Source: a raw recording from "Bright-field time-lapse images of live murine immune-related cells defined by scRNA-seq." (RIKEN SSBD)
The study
The depositors filmed single live mouse cells without labels, then isolated each with an automated cell picker and profiled it by single-cell RNA sequencing, which assigned its type. One set covers three cell lines (T cell, leukemia, hematopoietic progenitor), apparently imaged as a mixture (inferred from the file name); the other covers primary blood CD4+ T, CD8+ T and B cells.

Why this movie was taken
It is one of many recordings collected to pair a cell's bright-field appearance over time with its sequencing-defined type. This cell was typed as leukemia line. Greyscale transmitted light, Nikon Ti2-E inverted microscope, 20x objective, one focal plane; brightness is optical contrast and depends on focus, not a reporter. 30 frames, 1 min apart, 0 to 29 min. The field is a 32 x 32 µm crop, enlarged 4x to 0.08 µm per pixel, with fixed contrast and no frames dropped or averaged. The crop appears re-centred on the cell in each frame (inferred), so travel across the dish cannot be read. Any other cell in view is of unknown type. No treatment or stimulus is recorded; medium, temperature and substrate are unknown.

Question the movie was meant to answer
No specific question is stated for this movie; what do the shape, outline and internal texture of this cell look like over 29 min, and do they change?

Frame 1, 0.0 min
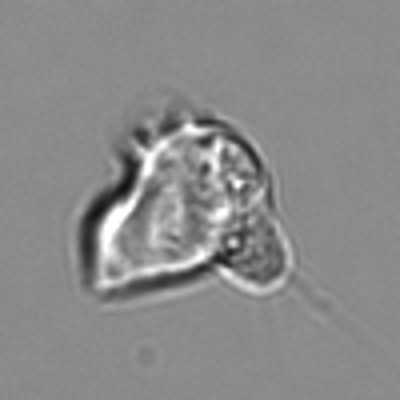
The subject is a single living mouse leukemia-line cell, its identity assigned afterwards by sequencing. In such cells, an actin cortex beneath the plasma membrane sets the outline: branched actin polymerisation pushes out ruffles and lamellae, while myosin II contraction pulls other regions in and can gather the rear into a uropod. The nucleus usually fills much of the interior, with mitochondria, lysosomes and vesicles packed around it. With no label or recorded stimulus, the movie asks how shape and internal texture behave over half an hour.

The cell is already polarised rather than resting as a sphere. It spans about 17 µm, with a broad, angular, smoother-textured body and, across a sharp notch, a rounded lobe full of granules and a refractile vesicle or droplet. Short projections along one shoulder, partly out of focus, are probably ruffles or microspikes. A thin strand runs from the granular lobe well beyond the cell, suggesting a retraction fibre or membrane tether still stuck to the dish. That would make the lobe a uropod-like rear and the broad body the front, although a single frame cannot show which way the cell travels. The lobe could also be a second cell pressed against the first; whether the two change shape together should help decide. The nuclear boundary is not clear.

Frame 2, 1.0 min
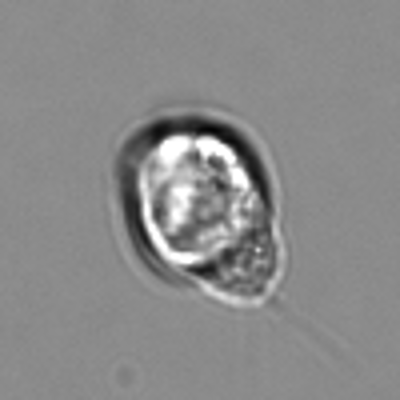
The cell has pulled in its spread front and rounded up within a minute. The angular corner of the body has withdrawn roughly 5 µm toward the granular lobe, leaving a smooth oval, and the projections along the shoulder are no longer visible. Retraction this fast probably means that actin-driven protrusion stopped, adhesions at the corner let go, and myosin II tension in the cortex drew the membrane in. The body's stronger rim and wider fringe suggest that the same volume is now packed into a taller shape. A focus shift could add to this, but the lobe's granules remain fairly crisp.

The lobe did not round up with the body. It stays granular and has a broader base, and the strand still extends from its tip, which fits a rear still tethered to the dish. The notch has become shallower and the outline more continuous, modestly favouring one cell over two. The ringed vesicle can no longer be identified; it may have moved or left focus.

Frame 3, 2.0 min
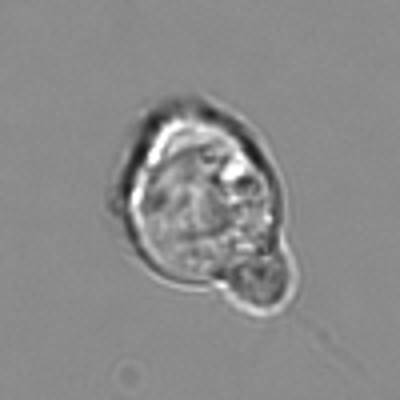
The cell does not stay rounded. Its front body broadens again and tapers toward the end opposite the lobe, where a blurred fringe probably marks a new ruffle above or below focus. A small nub also appears on one flank, perhaps a bleb or short ruffle. The thinner, weaker rim suggests that the body is flattening, though a focus shift could contribute. Rounding at 1 min therefore looks like a brief retraction between protrusive phases.

The interior now shows its layout. A smoother central region, partly bounded by a curved line, is probably the nucleus, while vesicles and granules crowd the side facing the lobe. Crawling leukocytes commonly carry their organelles behind the nucleus like this, supporting the lobe as the rear. The lobe has narrowed to a rounded knob about 5 µm wide behind a renewed notch, consistent with myosin-driven constriction. Granular cytoplasm reaches its neck, favouring one cell, and the strand persists beyond it.

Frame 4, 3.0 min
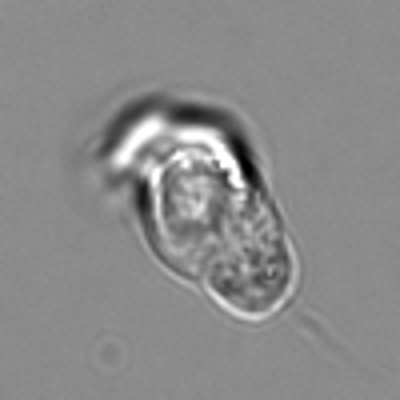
The cell stretches along its front-rear axis from the back while throwing up a new fold at the front. Relative to the dish, the main front edge has hardly advanced; instead the rear has slid about 2 µm further back toward the strand, and this accounts for most of the lengthening. The end opposite the lobe has thrown a thick, hooked fold about 3 to 4 µm out to one side. Its broad, blurred fringes suggest a raised ruffle or lifted lamella out of the focal plane, probably driven by branched actin. Behind it the body has narrowed, and the small nub on its flank is no longer distinct.

The rear has filled out: the lobe is now roughly 7 to 8 µm wide, and granules run without a visible boundary from beside the probable nucleus to its tip. The neck survives only as a shallow notch on one side. Cytoplasm and organelles have probably moved rearward as the body narrowed, so the constriction suggested at 2 min was at most brief. This continuity further favours one cell. The strand remains at the lobe's tip, consistent with a tethered rear.

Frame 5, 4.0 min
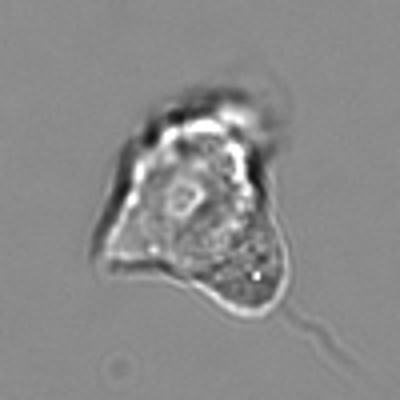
The cell has switched its main protrusion from the raised hook to a flank. The hook is gone, and a pointed, nearly organelle-free corner now reaches about 4 µm beyond the former outline beside the lobe. Its smooth texture fits a thin, actin-filled lamella that excludes granules; the hooked fold may have swung down and spread there, or it may have collapsed while a new site took over. Smaller, blurred ruffles persist at the far end, so protrusive activity is spread around the body rather than fixed at one leading edge. For all this activity, the cell has stayed within a few micrometres of where it began.

The body has widened, and the notch has opened into a shallow curve running into the granular lobe, strengthening the one-cell reading. A ring about 3 µm across is now sharp within the probable nucleus; it could be a nucleolus or an overlying vacuole, newly in focus. The rear strand has become wavy just as the rear moved about 2 µm forward, away from it, so the waviness is not a simple sign of slack.

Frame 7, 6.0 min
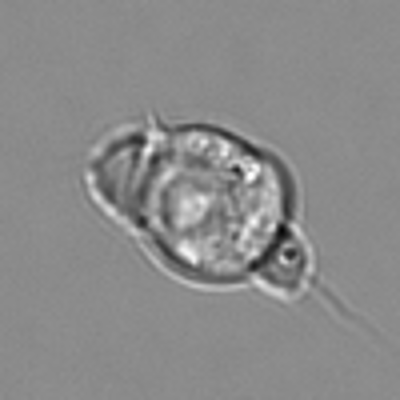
The cell starts to crawl, stretching its front forward and then pulling its rear after it. By 5 min the flank corner of 4 min had gone and the cell reached more than 20 µm: its folded front had advanced at least 6 µm and run out of view, while the rear moved only about 1 µm. So the switch to a flank front was brief, and the long-lasting axis was restored.

By 6 min the rear has jumped about 8 µm forward relative to the dish. The body has gathered into an oval, and the rear lobe has shrunk from about 7 µm to a 4–5 µm knob holding one dark-centred vesicle. Most of its granular cytoplasm has evidently moved into the body, probably squeezed forward by myosin II contraction as the rear was drawn in. That transfer strongly supports one cell, and the forward step confirms that the lobe is the rear; the dark line at the neck is probably a constriction or the edge of the taller body. An organelle-poor cap remains ahead of the probable nucleus, crossed by streaks that may be folds in slack membrane or ruffles. A spike stands at its base. The strand still trails from the rear along the path the cell has left.

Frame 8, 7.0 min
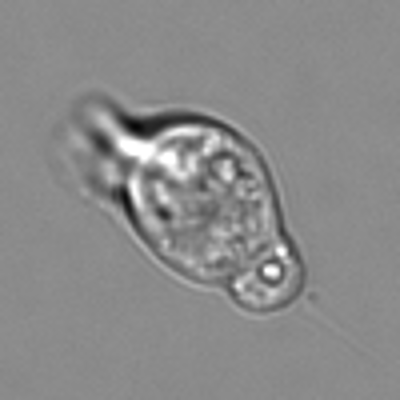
The cell keeps crawling, advancing about 7 µm in this minute, and its front cap rises into folds while cytoplasm re-enters the rear. Front and rear both move forward, the front by about 9 µm and the rear by about 6 µm. The organelle-poor cap that lay in focus ahead of the nucleus now appears as thick, blurred ridges reaching about 5–6 µm beyond the body. They are probably actin-driven ruffles lifted off the focal plane, much like the hook at 3 min. The spike at the cap's base is no longer distinct and may have merged into a ridge.

The rear lobe has widened to about 6 µm and regained granules, and the dark line across its neck is gone. That line was therefore a passing constriction or an edge effect of the tall body, not a lasting boundary between two cells. The lobe's vesicle, probably the same one, now has a bright centre; this reversal likely reflects a change in its height relative to focus. A focus change may also explain the lost nuclear outline and a newly sharp vacuole-like ring near one flank. The strand persists, straighter but fainter, so the rear probably remains tethered as it advances.

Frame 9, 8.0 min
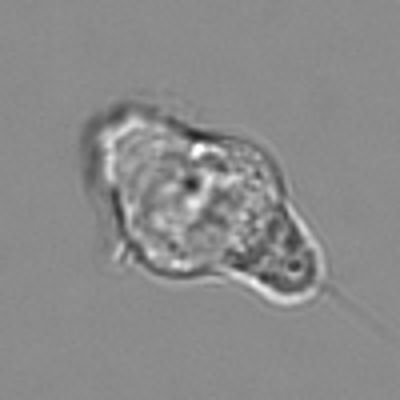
The cell has replaced its raised folds with a broad, blunt front that is continuous with the body. Ridges that stood 5–6 µm clear of it at 7 min have evidently swung down or been drawn back, and a nearly granule-free zone now lies behind a thick, blurred edge, probably still ruffling. Curved lines running through this zone could be folds in slack membrane or actin arcs, though fringes from the defocused edge could look similar. Two or three short spikes on one flank may be microspikes or retraction fibres.

Granules and vesicles now pack the space between the probable nucleus and the rear tip, restoring the front-to-rear order seen at 2 min. The rear has changed from a rounded knob to a broad-based cone, with no boundary across it, as cytoplasm refills it. Its vesicle is dark-centred again, and its rim contrast has reversed, so the rear probably shifted in height relative to focus. The straight strand still leaves its tip, consistent with a tethered, pulled rear.

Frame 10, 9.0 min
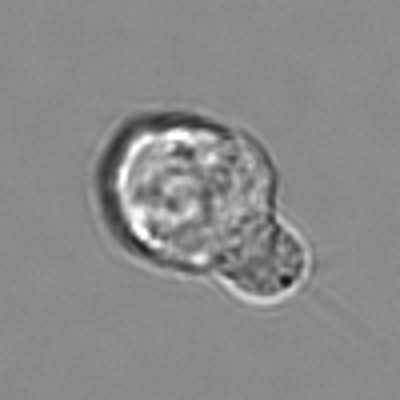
The cell has pulled in its broad front and rounded up again, as at 1 and 6 min. The blunt, granule-free front of 8 min has become a smooth dome, the flank spikes are gone, and the whole cell has shortened by roughly 3 µm. Protrusion has probably stalled while myosin II tension in the cortex drew the slack membrane in. The rim is thickest around the front, suggesting a steep, tall edge there, although defocus could exaggerate it.

Unlike at 6 min, the rear has not emptied. The lobe remains about 6–7 µm wide and full of granules, which continue across its neck into the body, even though a sharp notch has returned on one side. Front retraction therefore does not always require cytoplasm to be squeezed out of the rear. The lobe's tip now holds a compact dark body, perhaps the earlier vesicle at another height. The strand is fainter but still visible, so the rear is probably still tethered. The nuclear boundary is unclear.

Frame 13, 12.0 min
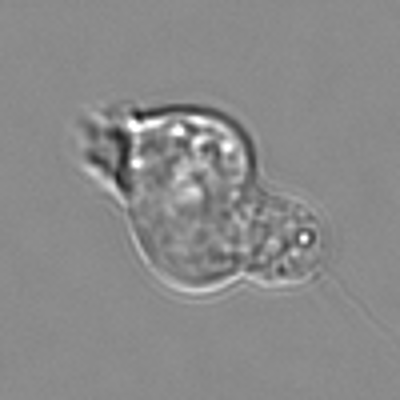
The cell completes another contract-and-extend cycle and sets off forward again. By 10 min it had gathered into a teardrop: the neck was gone, and most of the lobe had merged into the body, leaving granules near a short conical tip, while overall length stayed near 20 µm. The strand looked thicker then, either because membrane was drawn out at its base or because it had left focus.

By 11 min the cell had stretched to roughly 24 µm behind a ragged, spiked front that had moved about 6 µm ahead, probably built by renewed actin polymerisation and filled by cytoplasm pushed forward.

Now the rear has caught up, moving about 6 µm in a minute, and the whole cell lies nearly 10 µm ahead of its place at 9 min. The front has shrunk to blurred folds on one shoulder, while the body bulges smoothly along the neighbouring flank. Cortical tension has probably redistributed the cytoplasm. Notches again set off a granular lobe about 7 µm wide, so the neck is a recurring constriction. The strand is thin and gently bent, and the rear is still tethered.

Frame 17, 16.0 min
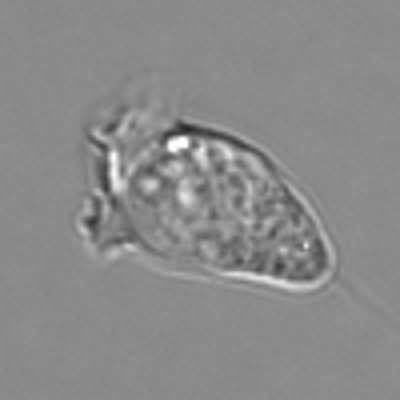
The cell crawls steadily front-first, covering about 22 µm in four minutes, while it rebuilds its front twice and relaxes its rear neck. At 13 min it pushed out a broad, granule-free front, reaching about 24 µm in length. By 14 min the thicker body had pulled back behind a thin, ragged veil, which had mostly withdrawn by 15 min. A crown of folds now projects about 3–4 µm ahead of the body, partly out of focus, and is probably a fresh burst of branched actin. Relative to the dish, front and rear both gained ground every minute, at about 5 µm/min on average, so the veils come and go on an advancing cell.

The neck shallowed and vanished, leaving a smooth cone with granules continuous from its tip to mid-body. Cortical constriction there probably eased, letting the lobe merge with the body without emptying. A curved front boundary now encloses a granule-poor region, probably the nucleus, although the tall body's edge could look similar; its pale spots may be nucleoli or overlying vesicles.

The strand was thick and wavy at maximum stretch, then thin again, so its shape is not a reliable tension gauge. It trails along the path just travelled, as a retraction fibre would.

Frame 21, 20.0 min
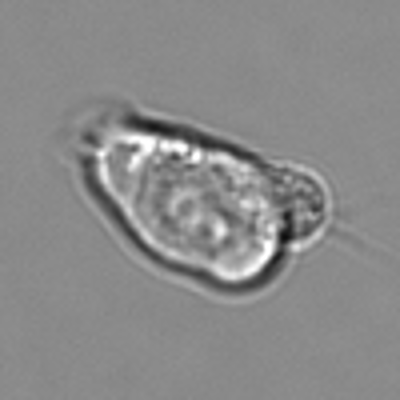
The cell turns, stalls and starts to lose ground as it runs through another contraction cycle. By 17 min it had moved about 7 µm, partly sideways, and its long axis had swung round; the front folds had shrunk to a thin veil while notches cut off a granular lobe. By 18 min, when the cell was about 50 µm from where it began, the front was a smooth dome and the lobe a short cone with a dark body at its tip. A broad, ragged veil then spread ahead of the body within a minute, probably a branched-actin lamella, and the lobe refilled. Yet that veil brought no advance: from 18 to 20 min the cell slipped 2–3 µm backward, so its front was probably gripping poorly.

Now the veil has collapsed to a blurred tuft at one front corner. The thick rim suggests a taller body under cortical tension, though defocus could exaggerate it. The lobe is a shorter knob, and a smooth, granule-free shoulder bulges beside its neck, perhaps bleb-like cytoplasm displaced by the constriction.

Large refractile vesicles lined one flank up to the new front at 19 min, so not all organelles trail the nucleus. Diverging lines at the tip, clearest at 18 min, suggest more than one retraction fibre.

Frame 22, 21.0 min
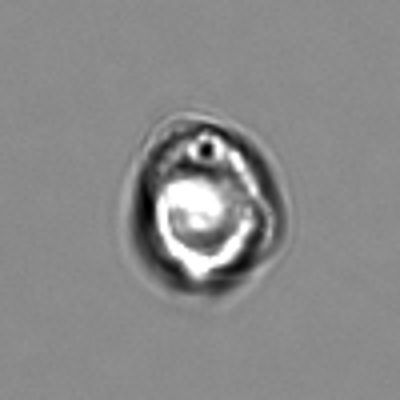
The cell has probably lost its grip at the front and been pulled back along its own tether, balling up as it went. Relative to the dish, the object now in view lies about 20 µm behind the cell's position a minute ago, within about 2 µm of the line of the rear strand. It is compact, about 13 by 16 µm including its fringes, with no long axis, granular lobe or neck; earlier contractions at 1, 6, 9 and 18 min never removed all of these together. The ground where the cell's rear stood is empty, and the part of the new site already in view at 20 min held nothing but the strand. A second cell moving in while the first left is therefore possible but unlikely.

The backward slip from 18 min and a move along the strand suggest that front adhesions failed while the rear fibre still held, so fibre tension and cortical myosin II contraction drew the body back; a broken tether would not pull it this way. Detachment followed by fluid drift is another possibility. The saturated centre fits a thick, near-spherical cell focusing light, though a focus change could add to it and would hide the nucleus and granules. A sharp, dark-centred vesicle lies at one end, but resemblance to the lobe's earlier vesicle does not prove identity. A folded edge along one flank may be slack membrane.

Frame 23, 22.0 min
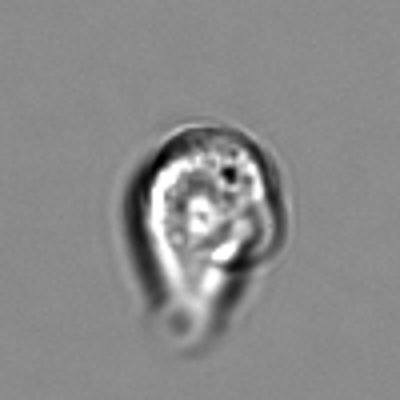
The cell breaks its rounded symmetry within a minute without moving across the dish. The compact body has become a pear nearly 20 µm long including its fringes, with a smooth, tapered extension growing from the end opposite the dark vesicle. The extension holds almost no granules and blurs toward a blunt tip, so it has probably lifted off the focal plane. Its smooth outline, unlike the earlier ragged veils, could mean that cortical pressure is pushing cytoplasm through a weakened patch of cortex, though defocus would also hide actin ruffles. A deep notch on one side of its base, beneath a folded shoulder, suggests local constriction or slack membrane.

Granules and vesicles now resolve around the dark vesicle, and the saturated centre has shrunk to a small bright spot. The body has probably become less tall, or focus has shifted. Granules at one end and clear cytoplasm at the other resemble the earlier polarity, but a very faint line, close to the former strand's direction, leaves the flank rather than the granular end. If it is the old tether, the cell is still attached and its inside has turned relative to the fibre.

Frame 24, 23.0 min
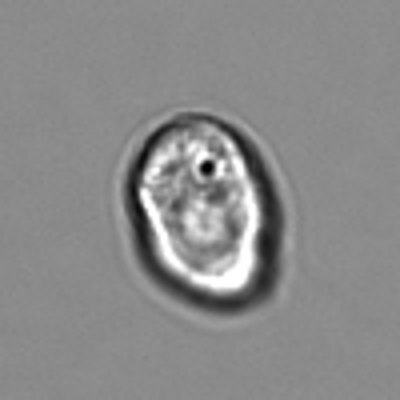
The cell has reabsorbed its extension and smoothed into a compact oval, so the protrusion at 22 min was brief rather than a lasting new front. The tapered end is now a broad, blunt dome, the notch and folded shoulder have gone, and overall length has fallen by about 1 µm. Cortical myosin II tension probably drew the tip in while cytoplasm filled the notched side, taking up the slack membrane.

Internal polarity outlasts this change. Granules still gather at one end around the dark vesicle, now a crisp, round, ringed body about 1 µm across, probably the same one in sharper focus. Toward the dome, a paler region with a curved border is probably the nucleus, though the tall edge's fringes could mimic that border. The thick rim there suggests a steep edge.

No rear lobe has returned. A barely detectable line still runs from the flank in the former strand's direction, so a thin or defocused tether may persist.

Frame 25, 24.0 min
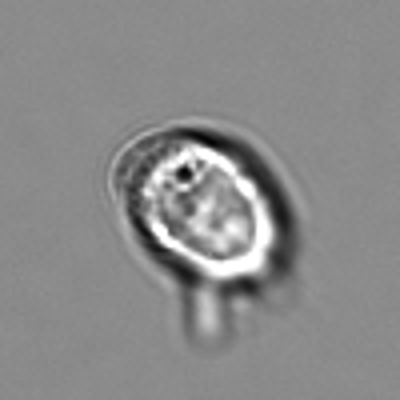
The cell is protruding from both ends again, in two different ways. From the dome opposite the dark vesicle, it has put out a smooth, blunt finger about 5 µm long and 3 µm wide, with a fainter nub beside it. Both are blurred, so they probably rise off the focal plane; they could be pressure-driven, bleb-like pseudopods or actin folds seen edge-on. This is the same end that extended at 22 min, so the front remains active even though each protrusion is short-lived.

At the vesicle end, a thin crescent, up to about 3 µm wide, now extends past the thick rim. Its sharp edge and fine granules suggest that cytoplasm is flattening close to the focal plane, perhaps against the dish. A granular, in-focus end opposite a raised, clear front recalls the earlier rear lobe, but it has no neck, and no strand leaves it or can be made out elsewhere in this frame.

The vesicle keeps its place beside the probable nucleus as the long axis tilts, so the body has probably turned as a unit.

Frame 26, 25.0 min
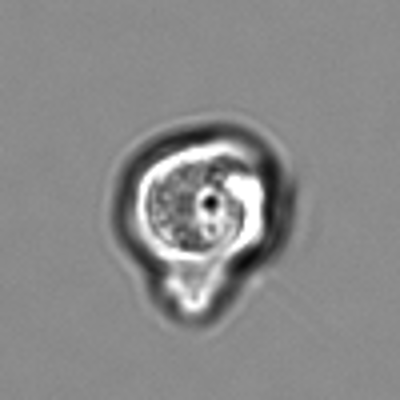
The cell has consolidated its clear front, withdrawn the opposite end and shifted its body about 3.5 µm. The blurred finger of 24 min is now a tapered cone about 4–5 µm long and 5 µm wide at its base. Its sharper edge suggests that it has come nearer the focal plane; cytoplasm probably widened the finger, or its neighbouring nub merged with it. The granular crescent has vanished into a rounder body, so any flattening there lasted about a minute.

The dark vesicle, probably the same one, now lies near the body's centre instead of beside the crescent end, but relative to the dish it has hardly moved. The rest of the cell has been redistributed around it, so neither rolling nor inward transport of the vesicle is needed. It may be held near an attached part of the cell, though one plane cannot show this. Fine granules fill much of the round interior, leaving the nucleus indistinct, and one flank's bright swelling may be a fold.

A very faint line beyond the cone's base follows the former strand's direction and is probably a retraction fibre, the old tether or a new one.

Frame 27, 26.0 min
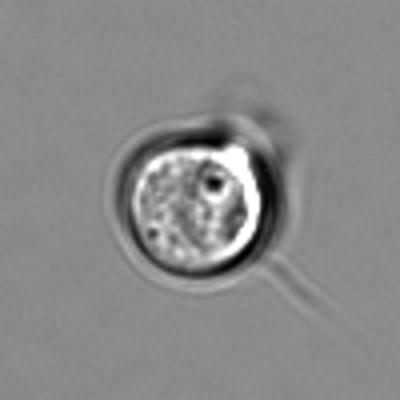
The cell has drawn in its clear cone and rounded up within a minute, as it did at 23 min, leaving a nearly circular body about 10 µm across inside its fringes. Cortical myosin II tension probably pulled the cone's cytoplasm back. Protrusion has not stopped everywhere: a faint, blurred veil now rises about 3 µm beyond the flank that swelled at 25 min, probably a thin ruffle well out of focus.

The faint line of 25 min is now a distinct strand about 10 µm long, leaving the body well to one side of where the cone stood. Its paired, blurred edges fit a retraction fibre or membrane tether away from the focal plane. It points the same way as the strand before 20 min and runs close to its former course across the dish, supporting one cell that has stayed tethered throughout; its weakness at 21–25 min was probably thinness or defocus.

The dark vesicle, probably the same one, has moved about 1.5 µm relative to the dish and now lies nearer the edge of the rounded body, as modest internal flow or a small turn of the body could produce. Granules fill the interior without a clear nucleus.

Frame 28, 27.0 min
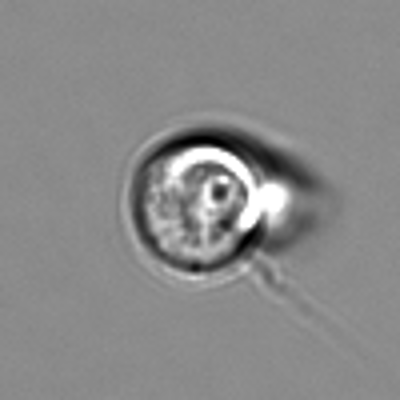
The cell breaks its roundness again, pushing a new blunt lobe from the flank between last minute's veil and the strand. The lobe reaches about 5–6 µm beyond the body and is blurred throughout, so it probably rises off the focal plane. An intensely bright spot about 3 µm across at its base suggests thick, rounded cytoplasm focusing light, more like a pressure-driven, bleb-like pseudopod than a thin sheet. The veil may have swung round and filled, or it may have collapsed as a new site took over.

The body stays nearly round, and the dark vesicle, probably the same one, shifts by only about 1.5 µm, so the new lobe has not drawn it out. Granules still hide the nucleus.

The strand keeps its direction but now looks kinked and thicker near its base, perhaps slack membrane or a change in focus. It leaves beside the new lobe, not opposite it, so, since it is probably the old rear tether, protrusion no longer follows the original front-rear axis.

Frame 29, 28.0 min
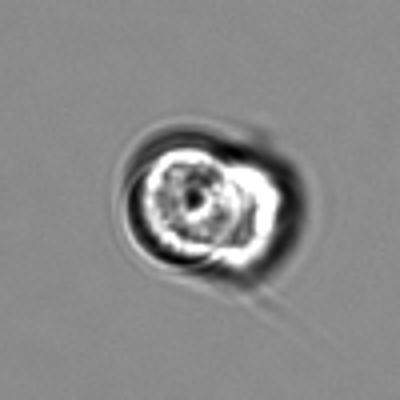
The cell has broadened its new lobe into a wide, rounded dome instead of pulling it back as it did its cone at 26 min. The tapering, blurred lobe of 27 min is now about 10 µm across, reaches 4–5 µm beyond the round body and has a strong, smooth rim; its intensely bright spot has become a band along that rim. Cytoplasm has probably flowed in and rounded the lobe up, supporting a pressure-driven protrusion over a thin sheet, although a focus shift also strengthens the rim everywhere.

A curved line at the lobe's base continues the body's circular outline. It could be old cortex left behind, as known beneath blebs, the nuclear edge, or one part overlapping another at a different height; a second cell is not excluded.

Granules and the dark vesicle stay in the original body, so organelles have not visibly followed. The strand is fainter and now leaves beneath the lobe's edge, probably because the lobe has spread over its base.

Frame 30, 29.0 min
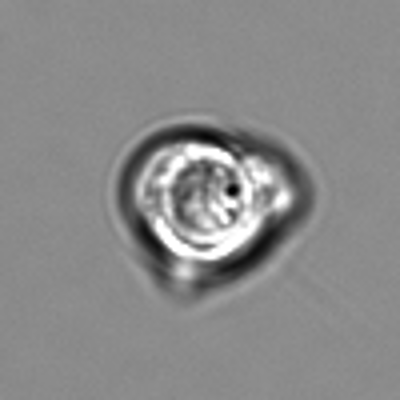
The cell does not keep its dome. It draws most of it back into a small, blunt corner and sends cytoplasm to other sides. A narrow, granular crescent now borders the opposite flank, and a blurred point with a bright spot pokes out beside it, probably a new bleb or ruffle off the focal plane. Cortical pressure is probably finding several outlets, with no single front.

A nearly complete ring, about 6–7 µm across, now has cytoplasm on both sides. This weakens my 28 min idea of old cortex left beneath a bleb and fits a nuclear edge or the border of a taller centre. The lobe's shrinkage as cytoplasm appears opposite makes a second cell less likely.

The dark vesicle, sharper and probably the same one, now lies nearer the shrinking lobe, but mainly because the cell's outline has shifted about 3 µm away from that side; the vesicle itself moved only about 1 µm relative to the dish. The strand is weaker than at 27 min but still runs in its old direction. The movie ends with the cell reshaping every minute yet lying only about 6 µm from its position at 21 min: it protrudes without crawling.

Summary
This leukemia-line cell crawls, is probably pulled back by its own tether, and then protrudes without getting anywhere. In leukocytes generally, branched actin pushes out ruffles, while myosin II tension pulls membrane in and moves cytoplasm; neither was labelled here. Although the crop follows the cell, the faint fixed background lets its travel be recovered.

From 0 to 4 min the cell reshaped almost in place. From 5 to 18 min it moved about 50 µm front-first, at about 5 µm/min from 12 to 16 min, with a changing, organelle-poor front, a probable nucleus, and a granular, uropod-like rear trailing a thin strand along its path, probably a retraction fibre. Front extension and rear retraction often alternated: at 5–6 min the front advanced first and the rear then jumped about 8 µm. The rear lobe narrowed, emptied and refilled, merging into a smooth cone by 16 min.

From 18 to 20 min it stalled and slipped back 2–3 µm. Between 20 and 21 min the object in view became compact and lay about 20 µm back, close to the line of the strand, most simply because the front let go while the tether held. Blunt, smooth protrusions then came and went (22, 24–25, 27–28 min), with net displacement of only about 6 µm. A strand, very faint at 22–23 min and clear from 26 min, kept its old direction.

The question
The movie clearly shows a changing outline: angular with a granular lobe at 0 min, an oval with a small knob at 6 min, a cone with a ragged front at 16 min, and a compact body with blunt protrusions at 24 and 29 min. Internal texture also changes: granules gather toward the rear at 16 min, whereas after 24 min the cell's outline shifts around a dark vesicle that itself moves only 1–2 µm a minute. One focal plane cannot separate height or focus from real changes in rim and texture. The 20–21 min jump is most likely the same cell, because it follows the strand, the old site was vacated and the visible part of the new site had been empty; a switch to a neighbour is not excluded. One cell cannot define its type's appearance.

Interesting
1. A probable recoil along the tether. The cell drew a strand behind it for about 50 µm, stalled, then lay 20 µm back within a minute. Stored fibre tension with failing front adhesion could explain this; detachment and fluid drift could too. I am confident in the displacement, less in identity and cause. Uncropped, faster imaging with a membrane marker, then laser cutting of the strand, would test it.

2. A possible change of protrusion mode. Ragged veils before 20 min gave way to mostly smooth, blunt protrusions after 21 min, when crawling stopped. In T cells, losing a stable uropod and lamellipodium by microtubule disruption favours blebbing and less persistent migration, through RhoA and ROCK (PMC2808253); weaker adhesion may also favour blebs. Confidence is low: focus is uncertain, and another leukemia cell from this plate showed both blunt lobes and ragged veils without this sequence. Membrane and actin labels in 3D, and varied adhesion, would test it.

3. A rear that empties and refills while crawling. Between 5 and 7 min, the lobe shrank and regained granules as the rear advanced about 14 µm. A contractile neck may pump cytoplasm forward. I am fairly confident of the exchange, not the mechanism. Labelled organelles, volume imaging and ROCK or myosin inhibition would test it.

